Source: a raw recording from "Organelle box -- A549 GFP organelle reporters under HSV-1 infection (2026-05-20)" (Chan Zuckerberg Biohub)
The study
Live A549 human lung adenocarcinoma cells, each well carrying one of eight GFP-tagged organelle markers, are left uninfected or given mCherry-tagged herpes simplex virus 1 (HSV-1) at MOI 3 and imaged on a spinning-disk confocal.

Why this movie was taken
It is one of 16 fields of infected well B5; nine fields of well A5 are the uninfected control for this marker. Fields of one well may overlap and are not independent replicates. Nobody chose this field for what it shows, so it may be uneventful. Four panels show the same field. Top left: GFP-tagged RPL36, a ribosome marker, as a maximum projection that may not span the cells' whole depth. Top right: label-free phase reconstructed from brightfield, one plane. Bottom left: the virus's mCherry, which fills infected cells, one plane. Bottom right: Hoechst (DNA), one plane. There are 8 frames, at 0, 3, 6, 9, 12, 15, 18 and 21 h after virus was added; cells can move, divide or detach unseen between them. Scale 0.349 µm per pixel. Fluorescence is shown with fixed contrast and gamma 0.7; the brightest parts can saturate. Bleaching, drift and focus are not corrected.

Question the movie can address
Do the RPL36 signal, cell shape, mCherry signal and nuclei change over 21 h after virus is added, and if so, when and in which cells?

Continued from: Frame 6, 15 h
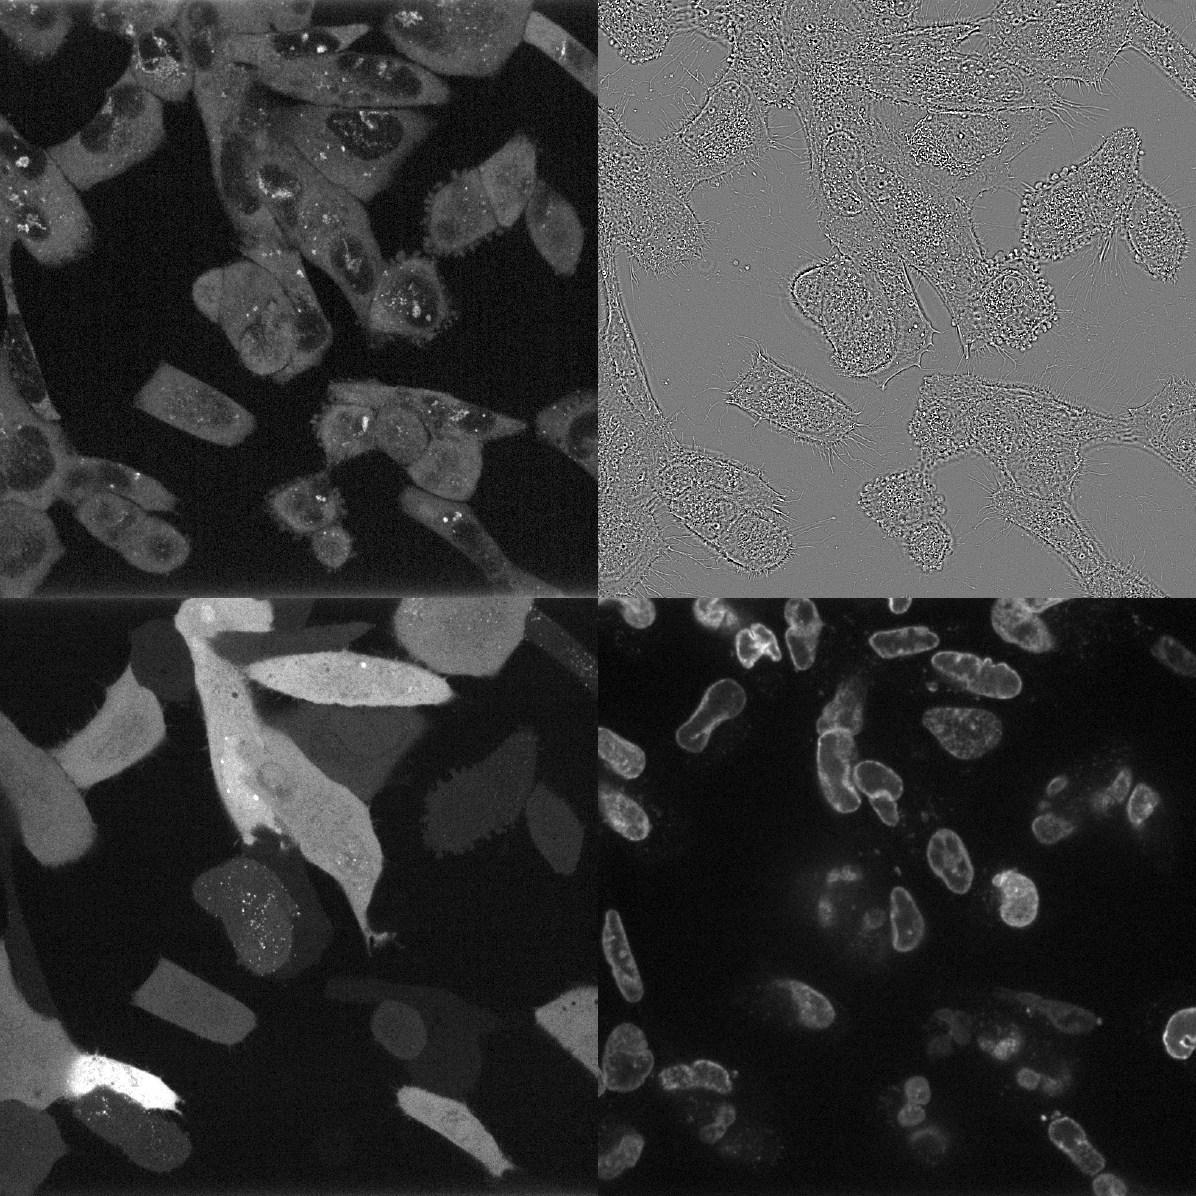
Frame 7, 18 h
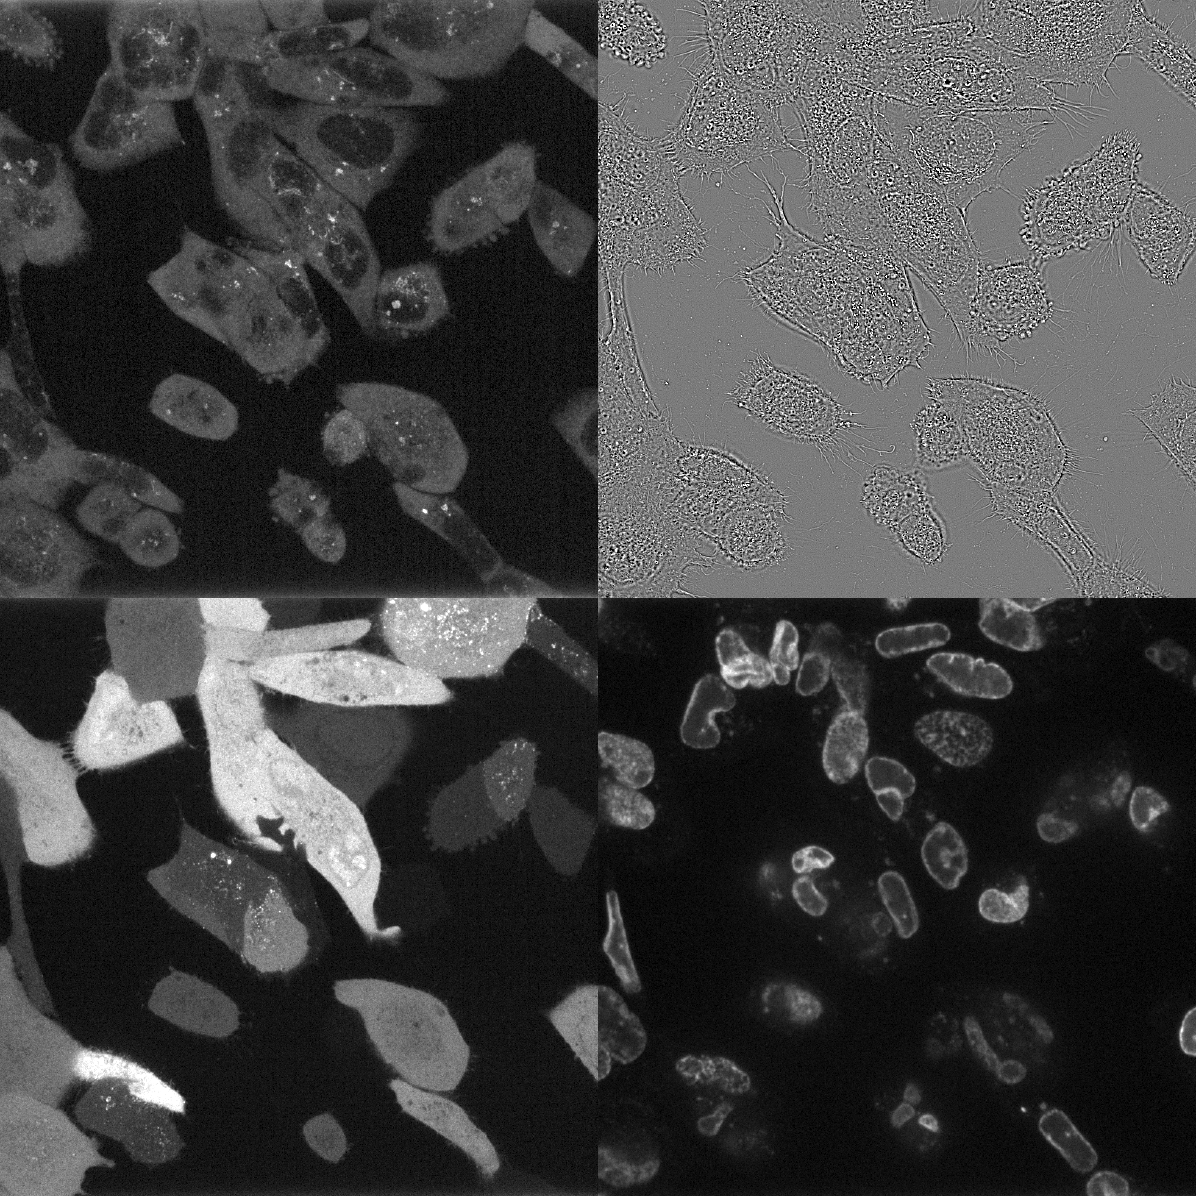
Late infection now advances on two fronts, with viral protein output still rising and nucleolar ribosome assembly probably failing. Most infected cells contain more mCherry; the two left-hand cells have more than doubled, and the blebbing cell with the brightest nucleus has become faintly positive. Nucleolar RPL36 has thinned to scattered dots or disappeared in most of the upper sheet while cytoplasmic RPL36 persists. The triangular upper cell has lost its nucleolar RPL36 although its mCherry remains dim, so its infection is proceeding but slow or low-output. In the upper left cell, bright RPL36 threads and clumps lie between the nuclei rather than inside them; displaced nucleolar material or aggregated protein could form them.

A cell in the central cluster has respread into a broad, mostly smooth-edged sheet as its mCherry rose, again placing blebbing early. Lower down, a flat cell, a rounded cell and a smooth neighbour that contained different mCherry levels are replaced by one large, evenly filled cell with several nuclei; viral fusion is possible, but so is spreading over neighbours. A small blebbing cell beside it stays separate.

mCherry puncta now also fill the rounded upper cell and one right-cluster cell, probably acid-resistant mCherry accumulating in lysosomes.

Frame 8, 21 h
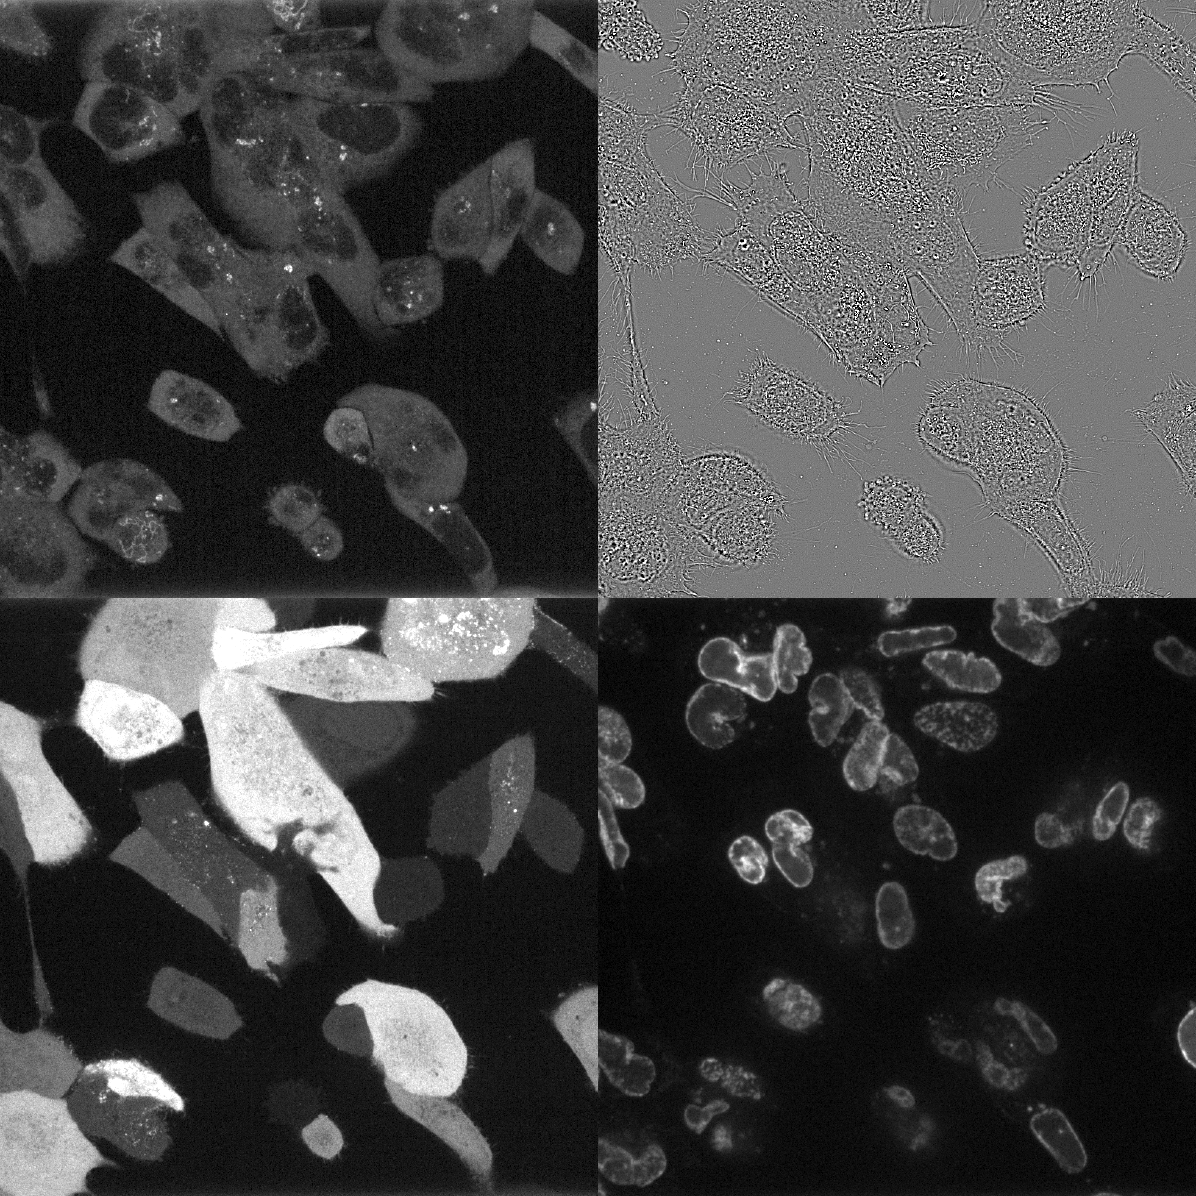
Infection is now reaching the laggards while early producers keep accumulating viral protein. The small cell against the large lower one and the larger cell of the lower blebbing pair have become faintly mCherry-positive, and the round cell beside the long cells' tip has strengthened; delayed first-round infection or spread from neighbours could explain them. The large upper left cell and the large lower cell have more than doubled, so translation probably continues although most nuclei lack bright nucleolar RPL36. A bright network of RPL36 threads now fills a small lower-left cell that held only dots at 18 h, and similar tangles appear in a cell at the top edge. They extend outside the nuclei, so they are not ordinary nucleoli; aggregation or binding to a cytoplasmic structure is possible.

The two long central cells may have fused. The boundary between them has largely vanished in mCherry and RPL36 and their nuclei have drawn together, as HSV-1 glycoproteins can drive, though overlap of similarly bright cells remains possible.

The central and right clusters have smoother, more angular margins, further supporting transient blebbing, yet a corner cell still blebs without detectable mCherry. mCherry puncta in the rounded upper cell have coarsened, consistent with lysosomal accumulation. The strongly positive cells retain mCherry, arguing against widespread lysis by 21 h.

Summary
HSV-1 delivers its genome to the nucleus and depends on host ribosomes for every viral protein. At 0 h, A549 cells build those ribosomes in bright RPL36-rich nucleoli within a nearly continuous sheet. One cell probably divided by 3 h, and its daughters rebuilt nucleoli by 6 h. mCherry first appeared in two cells at 6 h, reached six by 9 h, about ten clearly positive cells by 12 h and about twenty-five by 15 h, then kept strengthening to 21 h in many, but not all, cells.

The sheet opened at 6 h, with the first blebs, and retracted strongly by 9 h; many cells later lost their blebs. From 9 h, and widely by 15 h, chromatin formed rims around pale nuclear interiors, probably displaced by replication compartments (PMC6832731). Nucleolar RPL36 weakened in one of the first two positive cells between 3 and 9 h, then fragmented and faded in most infected nuclei by 18–21 h, while cytoplasmic RPL36 persisted at lower brightness. Ribosome assembly probably failed while existing ribosomes kept translating viral messages. Late on, bright RPL36 threads of unknown nature lay outside the nuclei of a few cells. Strongly positive cells mostly stayed attached.

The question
Largely answered. All four features change. Retraction begins at 6 h, mostly in cells without detectable mCherry, and is strong at 9 h: cell coverage falls from about 93% to 56%. mCherry rises asynchronously from 6 h. Chromatin remodelling begins in an mCherry-positive cell at 9 h and is common by 15 h. Nucleolar RPL36 loss begins in one mCherry-positive cell by 6–9 h, is clear in more at 12 h and in most by 21 h, whereas several faint cells keep bright RPL36 spots. The 0, 9, 12, 15 and 21 h frames show this best.

Uninfected fields differ. In three of them coverage rises from about 66–77% to 98–100%, mitoses continue, no mCherry-filled cell appears, and prominent nucleoli remain to 21 h. RPL36 beside the nuclei falls by about 23–25% there, perhaps through bleaching or crowding, against about 38% here, so only part of that dimming goes with infection. Two other infected fields retract and lose nucleolar RPL36 similarly, though less completely. The link to the infected well is therefore strong, but one well per condition, 3 h gaps and the lack of inactivated virus leave the cause incomplete.

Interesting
1. Blebbing often precedes or accompanies faint mCherry and then subsides. Exceptions are one cell of a lower pair and a corner cell that still bleb at 21 h, the corner cell without detectable mCherry. Early infection could activate actomyosin contraction, but stress could too. Moderate confidence in the order, low in the cause. Test: minute-scale imaging with UV-inactivated virus, mock inoculum and a ROCK inhibitor.

2. Viral output and nuclear change can separate. Of the two earliest positive cells, the lower became the brightest and lost nucleolar RPL36 by 9 h; the triangular upper cell kept it until 15 h, lost it by 18 h, yet stayed dim, with speckled chromatin. The isolated rectangular cell levelled off at low mCherry from 15 h. Restricted late expression is possible, as are focus and cell-shape effects. Moderate confidence in the pattern. Test: ICP4, ICP8 and late-protein staining after tracking.

3. The long central cells and the large lower cell may be syncytia, allowing virus to spread without release; another infected field also contains evenly filled cells with several nuclei. Low to moderate confidence, since overlap or spreading over neighbours could look alike. Test: mix cells with two membrane or cytoplasmic labels, take z-stacks, and infect with gB-deficient virus.

